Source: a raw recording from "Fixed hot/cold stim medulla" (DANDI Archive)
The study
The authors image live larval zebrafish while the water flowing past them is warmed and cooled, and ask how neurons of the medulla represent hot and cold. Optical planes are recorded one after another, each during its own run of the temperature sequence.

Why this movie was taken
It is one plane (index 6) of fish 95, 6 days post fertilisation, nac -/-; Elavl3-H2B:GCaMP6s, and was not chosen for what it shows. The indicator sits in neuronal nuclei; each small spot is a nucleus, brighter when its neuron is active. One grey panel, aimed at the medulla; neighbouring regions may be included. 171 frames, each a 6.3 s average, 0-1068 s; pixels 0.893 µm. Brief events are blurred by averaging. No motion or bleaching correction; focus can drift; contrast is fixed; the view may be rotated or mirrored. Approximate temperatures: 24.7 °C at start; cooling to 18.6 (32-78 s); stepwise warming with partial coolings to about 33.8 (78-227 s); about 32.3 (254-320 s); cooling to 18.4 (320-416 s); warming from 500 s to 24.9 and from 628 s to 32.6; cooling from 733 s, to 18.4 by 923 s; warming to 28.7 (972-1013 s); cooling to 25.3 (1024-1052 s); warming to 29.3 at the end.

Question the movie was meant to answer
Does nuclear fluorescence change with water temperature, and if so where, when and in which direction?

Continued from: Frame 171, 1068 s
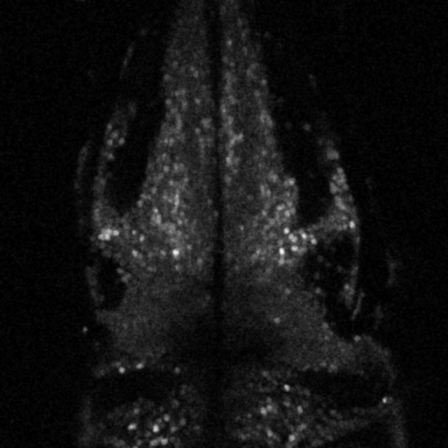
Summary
Skin thermosensors are known from other work to feed hindbrain circuits; here nuclear GCaMP6s reports calcium left by firing. During cooling (44-75 s, 364-408 s, 867-930 s), neurons in the lateral rostral hindbrain, cavity borders, possible ganglion and much of the medial medulla brightened. Deep cooling recruited most of them, while the fall from 32 to 25 °C (733-810 s) did not visibly recruit the lateral rostral patch. Many stayed active for tens of seconds in the cold, then faded through probable adaptation or rewarming; the medial cells halved within about 20 s of their peak in the second cold hold but lasted longer in the third.

Bilateral lateral groups beside the probable ears were strongest in heat (163-302 s, 659-716 s). Weaker versions appeared near 24-26 °C (126-144 s, 540-603 s, 1043-1049 s), so they do not simply follow rising temperature. A compact rostral group responded to heat slowly, from 201 and 691 s, outlasted early cooling, then faded. Caudal midline neurons were active at baseline and brighter in the cold.

Bursts at 641 and 1068 s, with probable movement, recruited much of the medulla but spared its rostral part. Together these patterns suggest distinct cold, warm and motor or arousal-related populations.

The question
Partly. Fluorescence changes selectively with temperature and in opposite directions. The lateral rostral population rises in cold (69, 396 and 905-930 s). The compact group rises in heat and falls during later cooling (201-302 s; 691-886 s). The lateral groups are warm-associated but less specific.

The main weakness is that the plane itself moves with temperature, so many gains and losses are cells entering or leaving it. Comparisons between frames with matching tissue outlines are therefore safest. The compact group is bright at 691 s (32 °C) but absent at 546 and 584 s (25 °C) in nearly the same plane. The lateral groups are brighter at 672 s (32 °C) than at 553-571 s (25 °C). The small lateral rostral cluster is brighter at 471 s (18 °C) than at 25 s (25 °C). Level versus rate of change remains unresolved, as does the tuning of most single cells.

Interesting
1. Broad activity appeared about 13, 20 and 16 s after warming onsets (641, 993, 1068 s), with smeared nuclei, and at 163 s late in a warming step. Warming may trigger swimming or arousal once a threshold is crossed. At 641 s the medulla gave its highest signal of the recording, so cells shifting through the plane cannot be the whole cause. Two other recorded planes of this fish also show a broad rise at 992-999 s, in one of them with sharp nuclei just after a smeared frame. What drives the movement is uncertain. Tail recording at varied onset times, with and without paralysis, would test this.

2. The compact hot-associated group builds over tens of seconds, persists into cooling and is stronger on one side. It could integrate heat or maintain a heat-related state. I am fairly confident of its recurrence, but less so of the asymmetry, since a tilted plane could produce it. Volumetric imaging of several fish with heat pulses of different lengths would test both.

3. Caudal midline neurons were bright before any stimulus (6-31 s), and nuclei in a very similar arrangement were brighter during all three cold periods and stayed so through two long holds. They may carry a slow motor or arousal state that cold enhances. My confidence is moderate for the cold enhancement and low elsewhere, because drift hides them in the warm. Long constant-temperature volumetric recordings with tail tracking would test this.

